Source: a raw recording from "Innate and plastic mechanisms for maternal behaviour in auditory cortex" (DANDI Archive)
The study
Mouse pups away from the nest emit ultrasonic distress calls, and virgin females can learn to retrieve them while co-housed with a mother and litter. The authors imaged calcium in excitatory or inhibitory neurons of female auditory cortex during pure tones, pup calls and tempo-morphed calls, asking how much call sensitivity is innate and how experience and oxytocin shape it.

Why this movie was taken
NV120 is a pup-naive virgin, never co-housed, a control for hearing calls under the microscope on three consecutive days; this is day 2. The file label lists call j1a (non-prototypical) and calls j5b and j6b (prototypical, i.e. with the most common interval between syllables). Sound times are not stored. In vivo two-photon imaging of a calcium indicator (type not recorded) in excitatory neurons; a cell brightens as calcium rises with firing. One grey panel, about 0.26 s per frame, 0–58.11 s, from raw frames 921–1154 of 1220. Running mean of 7 frames (1.8 s) blurs fast events; smoothed 1.3 px, fixed contrast, enlarged 1.5-fold. Motion and bleaching are uncorrected; fine flicker is photon noise. Scale not recorded; the view may be rotated or mirrored.

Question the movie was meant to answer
Do excitatory cells change brightness during this period of call playback, and if so which, when and for how long?

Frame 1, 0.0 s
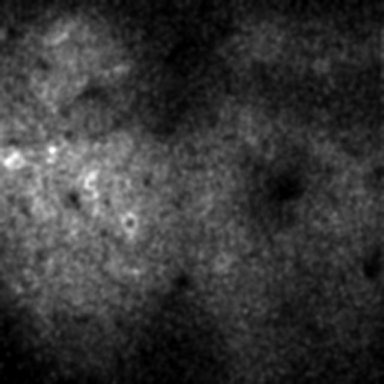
The tissue is auditory cortex of an awake or lightly restrained virgin mouse (her state is not given), where excitatory neurons, probably in layer 2/3, receive sound-driven input from thalamus and neighbouring cortical cells. When such a neuron fires, voltage-gated channels admit calcium, the indicator binds it and the soma brightens within a fraction of a second; buffering and pumping then dim it over a second or so. Excitatory cells here are typically sparse and selective, held in check by local inhibition, so a call may engage only a few of them. The experiment asks whether pup calls drive these cells in a female without pup experience, on her second day of hearing them.

At this moment most of the population looks quiet: the diffuse glow comes mainly from neuropil, the mesh of labelled dendrites and axons, and few somata stand out. One neuron forms a clear ring, its cytoplasm holding indicator around a dark nucleus, as expected of a healthy cell. A few brighter cells or processes lie nearby, but one frame cannot separate firing from high expression. The dark patches are probably blood vessels, in the plane or shadowing it from above, and small dark spots may be unlabelled or quiet somata.

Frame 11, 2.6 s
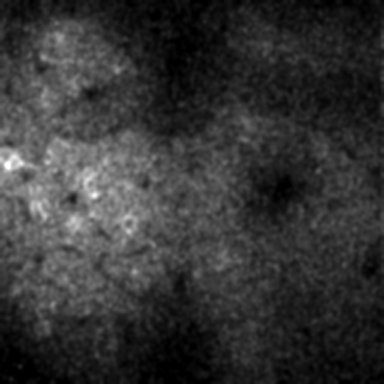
The brain slides sideways under the microscope by about a tenth of a cell-body width and has nearly settled by 2.6 s, so only part of the change can be read as firing. The tissue pattern otherwise stays the same, which argues against a large change in depth. Thin dark lines, perhaps capillaries, emerge below the ring-shaped neuron, probably because the averaging smears them less as the slide slows. Two bright spots beside the brightest cell fade within about 1.5 s, perhaps for the same reason.

The best candidate for activity is a small branched patch beside the small dark gap, across from the ring-shaped neuron. It brightens from about 0.8 s, is strongest around 1.3–2.0 s and is fading by 2.6 s. That rise and fall suits a short burst admitting calcium into a soma and its first dendrites, stretched by the averaging; a slide this small would not bring in a cell-sized structure. A second patch farther toward the brightest cell becomes clearer later. At 2.6 s a faint ring, probably another soma, begins to show in the dim tissue at the edge of the labelled area. The ring-shaped neuron does not brighten, and there is no population-wide response. Without sound times, none of this can be tied to a call.

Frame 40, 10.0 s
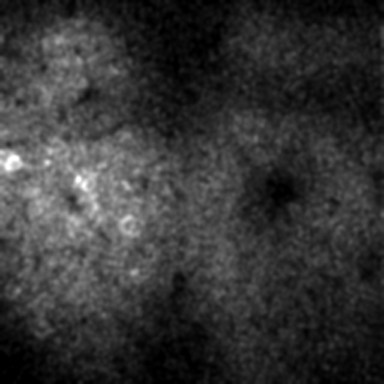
A neuron in the dim tissue at the edge of the labelled area probably fires weakly, twice. Its soma appears as a thin ring around a dark nucleus, brighter on one side, is strongest around 3.6–4.1 s, is nearly lost by about 7 s and returns faintly at 8.2–9.2 s. Calcium entering a cell with low resting signal would light its cytoplasm in this way.

A second candidate lies in the neighbouring tissue lobe. A tapered body with short processes brightens from about 3.5 s, peaks near 4.9 s and fades by about 6.5 s, as a short burst in a soma and its first dendrites might look. The patch beside the small dark gap also rises slightly at 5.1–5.6 s.

A second ring-shaped neuron, between the brightest cell and the first ring, gains a bright spot on its flank at 8.7 s that is stronger by 9.7–10.0 s. This could be local calcium or a dendrite crossing the plane. Movement explains these changes less well now: the sideways slide is almost over, and the first ring and the probable capillaries vary no more than photon noise does in nearby tissue. The population shows no shared rise.

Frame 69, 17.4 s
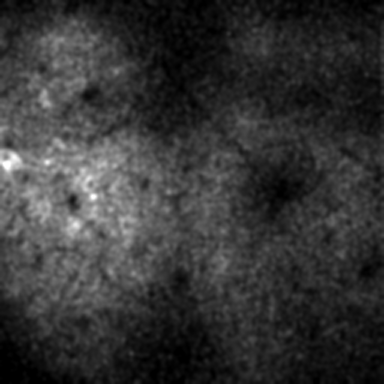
The cell beside the small dark gap, across from the first ring-shaped neuron, is the strongest candidate so far for a firing excitatory neuron. It brightens by 11.3 s, is strongest around 12.3–13.3 s and is much dimmer by 14.8–16.1 s, though not gone. A burst, or several in succession, could load the soma with calcium faster than pumps clear it, and the averaging would stretch the rise and fall.

A thin process between this cell and the second ring brightens in the same seconds and fades with it, so it is probably one of the cell's dendrites receiving calcium too. The first ring stays visible through 16.1 s without a similar rise, and the tissue around it holds its position, so the activity is local.

The bright flank of the second ring-shaped neuron fades by about 12.5 s; its ring is clearer by 14.8 s. By 17.4 s a spot beside it has brightened and the gap cell has begun to rise again. There is no clear population-wide response.

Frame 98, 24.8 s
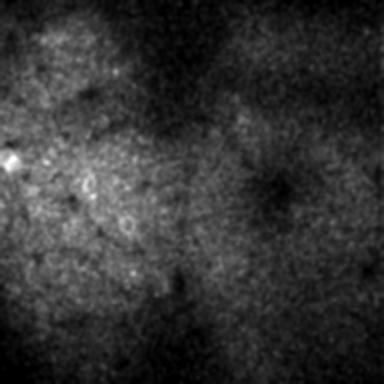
The cell beside the small dark gap gives another plausible firing event, probably the same neuron that brightened near 13 s. It is strongest around 18.2–18.7 s, clearly dimmer by 20.0 s and almost lost in the neuropil by 21.0 s. That decay would suit pumps and buffers clearing calcium after a short burst. The first ring-shaped neuron stays visible as the patch dims, and the tissue pattern holds steady, so loss of focus is the weaker explanation.

The neuron at the edge of the labelled tissue shows faintly again around 20.0–21.5 s and then sinks back, too weak to count as more than a possible brief burst. The second ring is indistinct at 20.0 s and looks like a complete, elongated ring by 23.6–24.8 s, without a rise in brightness beyond the photon noise. The spot beside it stays bright for several seconds and weakens only at the end, more like a labelled process than a brief burst. No shared population response appears.

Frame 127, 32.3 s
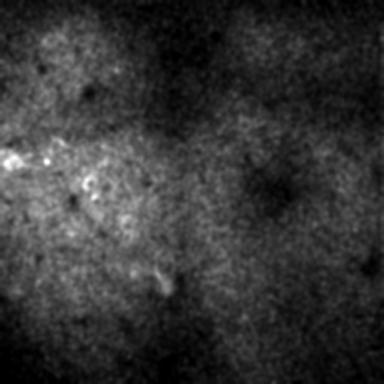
A neuron beside the dark notch at the edge of the labelled tissue has probably begun to fire. It is a tapered body with a thin process, absent at 31.0 s and clear at 32.3 s. A burst could fill soma and dendrite with calcium this quickly. The cell was probably there but dim before, since a faint patch in its place brightens slightly near 25 s and again near 27.5 s. The surrounding tissue does not shift measurably as it appears, so firing is the likelier reading, though a process meeting the plane lengthwise could look similar at first. Its decay would help decide.

The patch beside the small dark gap brightens again, more weakly, at 25.6–27.1 s, shrinks to spots by 28.7 s and is faint by 31.0 s, consistent with a further small burst. The first ring is hard to see around 27–28 s and clearer by 29.7–31.0 s, a change no larger than the photon noise nearby. No population-wide response appears.

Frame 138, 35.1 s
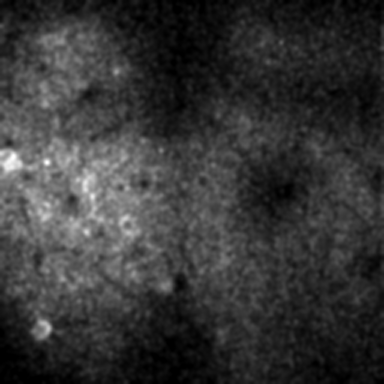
The excitatory neuron in the dim tissue at the edge of the labelled area lights up far more strongly than in its faint showings near 4 and 9 s, and it is the strongest firing candidate so far. It is not visible at 34.0 s, is a faint ring at 34.6 s and by 35.1 s is a bright soma with a dimmer centre, as expected when calcium rises in cytoplasm around an indicator-poor nucleus. A burst in a cell with low resting calcium could do this; the averaging probably slows the apparent rise.

The neuron beside the dark notch peaks just before, around 33.3 s, as a bright body with its process attached. The process is mostly gone by 35.1 s while the body dims gradually. A rise over about 2 s followed by a slower fall suits calcium entry and clearance, with the thin process clearing first, but the plane leaving the process would also shorten it. The tissue around both cells stays aligned, and the rings change no more than noise does. No population-wide response appears.

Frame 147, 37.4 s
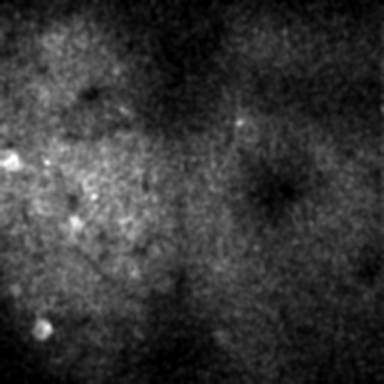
Two excitatory neurons have probably fired in overlapping bursts, and this is the best evidence for activity so far. The soma near the edge of the labelled tissue keeps filling with calcium signal, is strongest around 35.8–36.6 s with its nuclear centre nearly masked, and has dimmed by 37.4 s, when the darker centre shows again. The cell beside the small dark gap starts rising at about 35.1 s, is strongest around 36.1–36.9 s and weakens by 37.4 s. Short processes around it, including one pointing toward the second ring, light with it and fade, probably its dendrites.

A third, much fainter soma appears in the dim tissue beyond the dark notch, peaks near 36.1 s and is nearly gone by 37.4 s. The neuron beside the notch meanwhile keeps dimming, as if clearing its calcium. The first ring-shaped neuron stays recognisable and the tissue holds its position, so focus loss explains these rises poorly. The overlap could reflect shared input or coincidence; most cells do not join in, and no call can be assigned.

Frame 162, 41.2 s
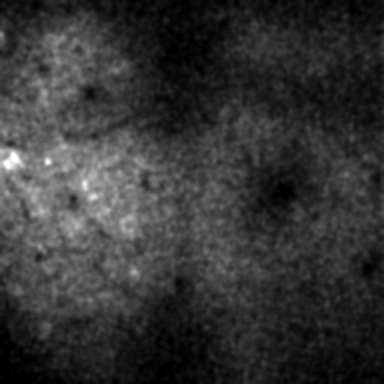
The edge neuron and the cell beside the small dark gap now return toward rest, probably because firing has stopped and pumps and buffers are clearing their calcium. The soma near the edge of the labelled tissue loses about half its remaining signal between 37.4 and 38.7 s, is a thin ring around a dark nucleus by 39.4 s and is barely visible by 41.2 s. The gap cell fades alongside it, and only a diffuse glow remains by about 40 s.

The first ring-shaped neuron is clear at 38.7–40.4 s as both cells dim, and the edge soma keeps its outline while losing signal, as expected from calcium clearance rather than loss of the cell from the plane. The averaging hides the true decay rate.

Two compact spots, one on each side of the broad dark cleft beside the neighbouring lobe, brighten together around 37.6–37.9 s and fade by about 39 s. They are too small to be somata and are more likely labelled processes, active or briefly in the plane. Most cells show no comparable response.

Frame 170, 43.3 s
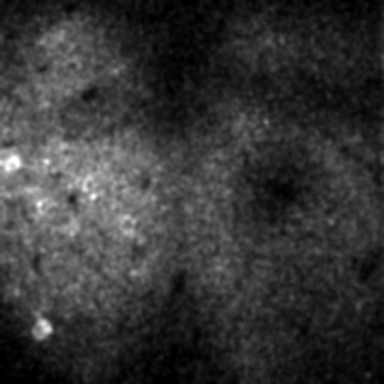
The excitatory neuron near the edge of the labelled tissue is probably firing again, reloading its soma with calcium about 7 s after its peak near 36 s. Its faint outline is in place at 41.2–41.5 s, brightens from 42.0 s and is strong by 43.0–43.3 s. The signal fills the cytoplasm unevenly around a dimmer centre, probably the nucleus, and a short stub, perhaps the base of a dendrite, emerges from the soma. A further rise in the same cell suggests it can be driven repeatedly, by sound or spontaneously; no call can be assigned.

The tissue around it does not shift measurably, and the rings and probable capillaries vary no more than photon noise, so sharper focus is unlikely to explain the rise. A compact spot brightens across the small dark gap from the first ring, separate from the gap cell, which stays dim. The spot is smaller than a soma and could be an active process or one coming into the plane. Most cells show no comparable response.

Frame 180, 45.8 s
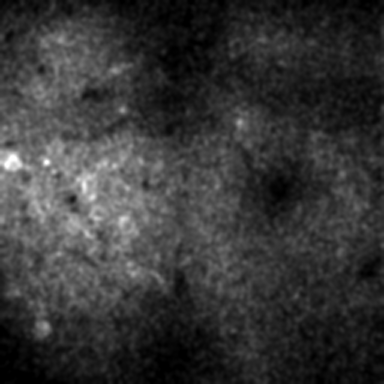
The excitatory neuron near the edge of the labelled tissue is probably ending this burst, with pumps and buffers clearing its calcium. Its soma stays bright through about 44.0 s, then dims steadily from 44.5 s and by 45.8 s keeps only about half its peak signal. The first ring-shaped neuron remains recognisable while this happens and the tissue holds its position, which favours clearance over simple loss of focus. Unlike the decay after 37 s, this one leaves no clear thin ring around a dark nucleus, perhaps because it has not run as far.

The compact spot across the small dark gap fades by 45.1 s. By 45.8 s a thin curved process emerges near the dark notch, in the place where a tapered cell with a process brightened at 32.3 s. It is probably the dendrite of the same neuron starting to fill again. One compact spot on the far side of the broad dark cleft, also seen near 38 s, brightens once more. Most cells show no matching response.

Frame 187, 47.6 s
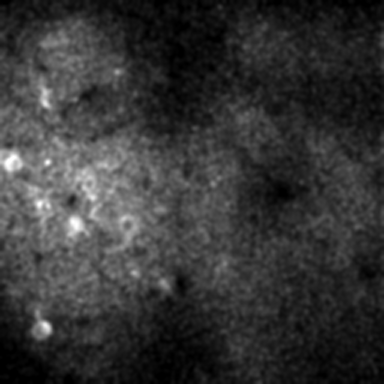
The two strongest firing candidates are probably active together again, joined by others. The cell beside the small dark gap starts to brighten at 46.1–46.3 s, is strong by 46.6 s and holds through 47.6 s. A short process attached to it and a forked one toward the second ring brighten with it, probably its dendrites; a curved process beneath the first ring appears at the same time and may be another. The neuron at the tissue edge follows: still a dim disc at 46.3 s, it brightens mainly from 47.1 s, with signal concentrated on one side of a dark centre, probably the nucleus, and a dendrite-like stub now clear. Near 35 s the edge neuron rose first, so shared input remains possible but a fixed firing order looks unlikely.

The neuron beside the dark notch also lights again: its curved process comes first, then a compact body by 47.6 s, much as its process shortened while the body stayed lit near 34 s. A tapered structure in the neighbouring tissue lobe starts to brighten, as do paired spots across the gap. The first ring shows no comparable rise, so this is a local group of cells rather than a population-wide response.

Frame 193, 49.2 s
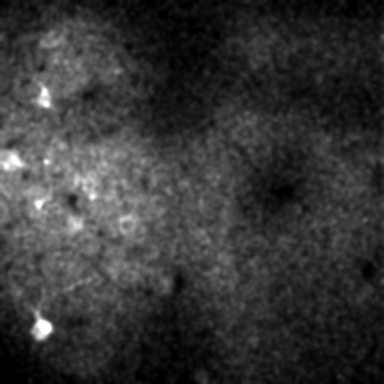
The excitatory neuron at the tissue edge is probably in its strongest burst so far, with calcium rising in its dendrites as well as its soma. The soma brightens steadily until about a third of it reaches the display limit by 49.2 s. Its stub now forks, confirming it as the base of a dendrite, and a thin, beaded branch running into the neuropil emerges from 47.9 s and is clearest around 48.6–48.9 s. In deep pyramidal neurons of mouse visual cortex, calcium in the main dendrite closely follows that in the soma (PMC6974354), and spikes travelling back from the soma could light such a branch here.

A second neuron joins it. In the neighbouring lobe, the tapered body that brightened near 5 s becomes a bright triangle with a thin process, strongest around 48.9 s, consistent with a burst filling a soma and its first dendrite. A compact spot across the small dark gap brightens too. The cell beside the small dark gap dims from about 47.9 s while the edge neuron still rises, so the two overlap without sharing a time course. The first ring remains in focus without a comparable rise, arguing against a population-wide response.

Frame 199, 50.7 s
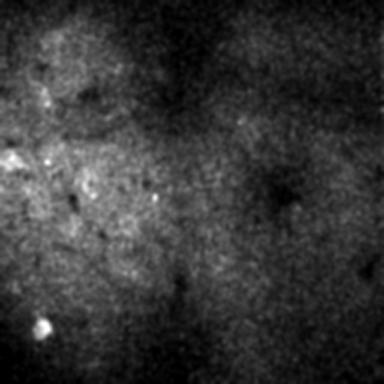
The edge neuron probably still holds much of its burst calcium in the soma while its dendrites clear first. The beaded branch is nearly gone by 49.9 s, and the forked stub loses most of its signal by 50.7 s, when the soma has lost only about a fifth of its own, mainly on the side away from its brightest crescent. Thin dendrites can clear calcium faster than a soma because they have more membrane for their volume. A small shift off the branch would look similar, but the surrounding tissue stays aligned and the first ring changes no more than photon noise.

The triangular neuron in the neighbouring lobe fades at the same time, to about half by 50.7 s, and the gap cell continues its slower decay. The spot across the small dark gap dissolves into a diffuse patch by 50.2 s. Several cells are therefore dimming together after overlapping bursts. A compact spot beyond the second ring appears from 49.9 s and sharpens by 50.7 s, more likely a process, active or entering the plane, than a soma. No population-wide response appears.

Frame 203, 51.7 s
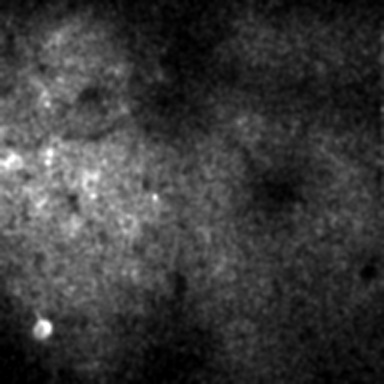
The edge neuron probably starts firing again before it has cleared its last burst. Its soma reaches a shallow low at about 51.2 s, roughly a quarter below its signal at 49.2 s, then turns upward by 51.7 s. A thin, straight dendrite reappears at the soma from about 51.5 s as the cell body begins to rise. Soma and dendrite brightening together is what fresh spiking would produce. The strongest signal stays on one side, and a dimmer wedge, probably the indicator-poor nucleus, remains clear.

Beside the brightest cell, a second compact spot emerges at 51.2 s next to an existing one and is as bright by 51.7 s. The spot beyond the second ring is at its brightest around 51.2 s. Either could be local calcium in a process or a process entering the plane. The gap cell stays diffuse, with at most a slight rise. The first and second rings change shape only within the photon noise, and no population-wide response appears.

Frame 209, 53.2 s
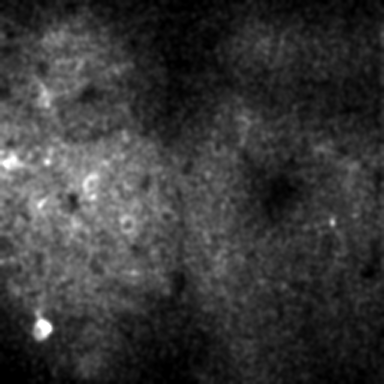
The edge neuron is probably firing further, because its soma keeps brightening instead of clearing. By 53.2 s its signal is back close to the 49.2 s peak, about a third of the cell body is at the display limit, the dimmer, probably nuclear, area has shrunk to one side, and the base of the dendrite is thicker and brighter. Soma and dendrite rising together favours renewed calcium entry.

The triangular neuron in the neighbouring lobe brightens again as well, more weakly than at 48.9 s, peaking around 52.7 s with thin processes traceable from its body. The elongated spot across the small dark gap from the first ring brightens by 52.0–52.2 s and weakens by 53.2 s, too small to assign to a soma. These repeat the grouping seen near 49 s, which could mean shared input or a small common movement, although the tissue pattern shows no measurable shift. A compact spot appears in the far tissue from 52.7 s, perhaps a process entering focus. The first ring is sharp around its dark nucleus but does not brighten beyond noise, and most cells show no matching rise.

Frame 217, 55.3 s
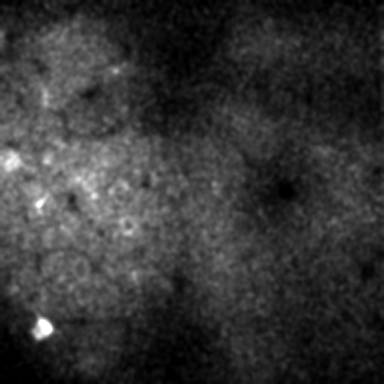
The edge neuron is probably still firing, or clearing its calcium unusually slowly, since its soma has now stayed bright for about 7 s with only a shallow dip near 51 s. After its burst near 36 s it lost most of its signal within a few seconds, so one brief burst would not easily explain this. Repeated bursts arriving before the last has cleared would. About a third of the soma is at the display limit, which flattens the peaks but leaves falls in the rest visible, and the signal is level from 53.2 to 55.3 s.

The dimmer, probably nuclear, area persists, but the soma becomes more angular and its dendrite, longest around 54.0–54.3 s, is faint by 55.3 s. The dendrite may be clearing first, or a small local shift may be moving the plane across the cell; the wider tissue stays aligned. The compact spot in the far tissue peaks near 54.0 s and is gone by 55.0 s. The elongated spot across the small dark gap brightens by 54.3–54.5 s and remains bright, probably a process. Most cells still show no matching rise.

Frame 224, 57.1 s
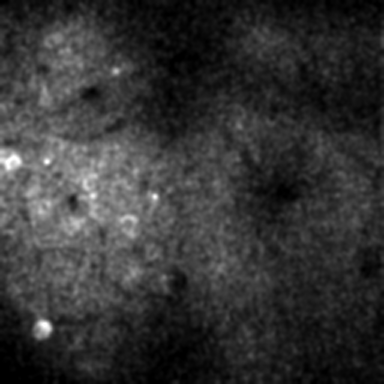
The edge neuron is probably coming down from its long bright period, with pumps and buffers now removing calcium faster than firing admits it. Its soma is still very bright at 55.8 s, then dims through 57.1 s until only one side remains near the display limit and the darker area, probably the nucleus, shows more clearly. This ends about 8 s of high signal, broken only by the dip near 51 s, suggesting repeated or prolonged firing rather than one brief burst.

By 56.3 s the soma changes from angular to round and loses its dendrite, which could include a small shift of the plane. It then keeps its round outline as it dims further, which favours clearance for that later part.

The cell beside the small dark gap begins to brighten again from about 56.3 s, while the elongated spot across the gap disappears and a faint ring is left near it. The compact spot beyond the second ring, seen near 51 s, returns at 56.3 s and strengthens, probably a labelled process. No population-wide response appears.

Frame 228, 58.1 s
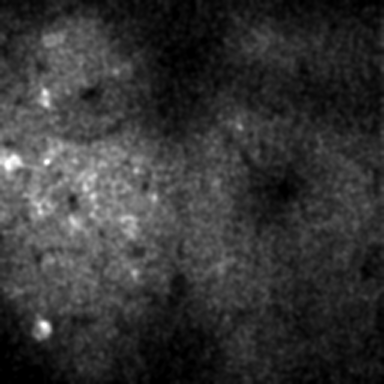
The edge neuron is probably still clearing calcium, but it has not returned to rest when the movie ends. Its fall slows after 57.3 s, and it keeps well over half of its peak signal, mostly in a bright crescent, probably thicker cytoplasm beside the nucleus. The base of its dendrite shows faintly again by 58.1 s; either it has a little new calcium, which might explain the slower fall, or the plane has met it again.

The cell beside the small dark gap brightens modestly and the triangular neuron in the neighbouring lobe rises from 57.6 s, so both may be entering further bursts that the movie cuts short. The compact spot beyond the second ring fades.

Over the movie, this pup-naive female's best activity candidate is the edge neuron, weakly active near 4 and 9 s and strongly from about 34 s. The cells beside the small dark gap, beside the dark notch and in the neighbouring lobe are less certain. Most cells stay quiet. Without sound times, none can be called call-responsive.

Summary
Excitatory neurons in auditory cortex admit calcium when they fire. The indicator then brightens the soma, which dims again as pumps and buffers clear the calcium. In this pup-naive virgin most cells stayed quiet, as expected where firing is sparse and held in check by inhibition.

The clearest exception was a neuron at the edge of the labelled tissue. It showed as a faint ring near 4 and 9 s, then probably fired strongly in three episodes. The first peaked around 35.8–36.6 s and was nearly gone by 41.2 s. The second peaked at 43.5–44.0 s and had about half decayed by 45.8 s. The third rose mainly from 47.1 s, stayed bright for about 8 s with a dip near 51.2 s, and was still clearing at 58.1 s. A dendritic branch lit with it near 48.6–48.9 s.

A cell beside the small dark gap brightened around 2, 5, 13, 18.4, 26.6, 36.4, 47 and 58 s, at its strongest together with nearby processes, probably its dendrites. A neuron beside the dark notch rose near 33.3 and 47.5 s, and one in the neighbouring lobe near 5, 48.9 and 52.7 s. The brain slid slightly sideways in the first 3 s; after that no shift was measurable, and the flicker of the ring-shaped neurons and thin dark lines was mostly photon noise.

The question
The movie answers it partly. At least one excitatory cell very probably changed brightness, and three others probably did. The edge neuron is not visible at 0.0 and 32.3 s, is bright at 43.3 s, peaks at 49.2 and again at 53–55 s, and is dimmer but still lit at 58.1 s. Its strong episodes lasted roughly 6 s, 4 s and more than 10 s, though averaging stretches the edges of each. The gap, notch and lobe cells had events of about 2–5 s. No population-wide response appeared, but small or brief responses could be missed. Without sound times, no cell can be called responsive to calls, and spontaneous firing remains possible.

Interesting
1. The edge neuron went from weak to long, repeated activity. This could reflect changing stimuli, growing excitability, a shift in the animal's state, or an unhealthy cell. A cell in the same place also brightens and recovers in this mouse's other two day-2 clips, which argues against a one-off focus change. In another study, prolonged bursts to a trained sound in layer 2/3 were largely absent from untrained mice (PMC7459331), so sound-aligned, unsaturated traces would be worth having. I am fairly sure of the pattern, not its cause.

2. The edge and gap cells overlapped near 36 s and 47 s, with the edge cell leading first and following later. Over the whole movie their brightness is essentially uncorrelated, and the gap cell often rose alone, so steady shared input is unlikely; confidence is moderate. Repeating this on the full recording against shuffled data would help.

3. Around 46–49 s the gap, notch, lobe and edge cells lit within about 3 s of one another. A sound, a change in arousal or a body movement might drive such a group, or chance might; movement more often lowers than raises spiking in mouse auditory cortex, though cells differ (PMC6751373). Confidence is low. Stimulus times, with body and pupil tracking, would separate these.

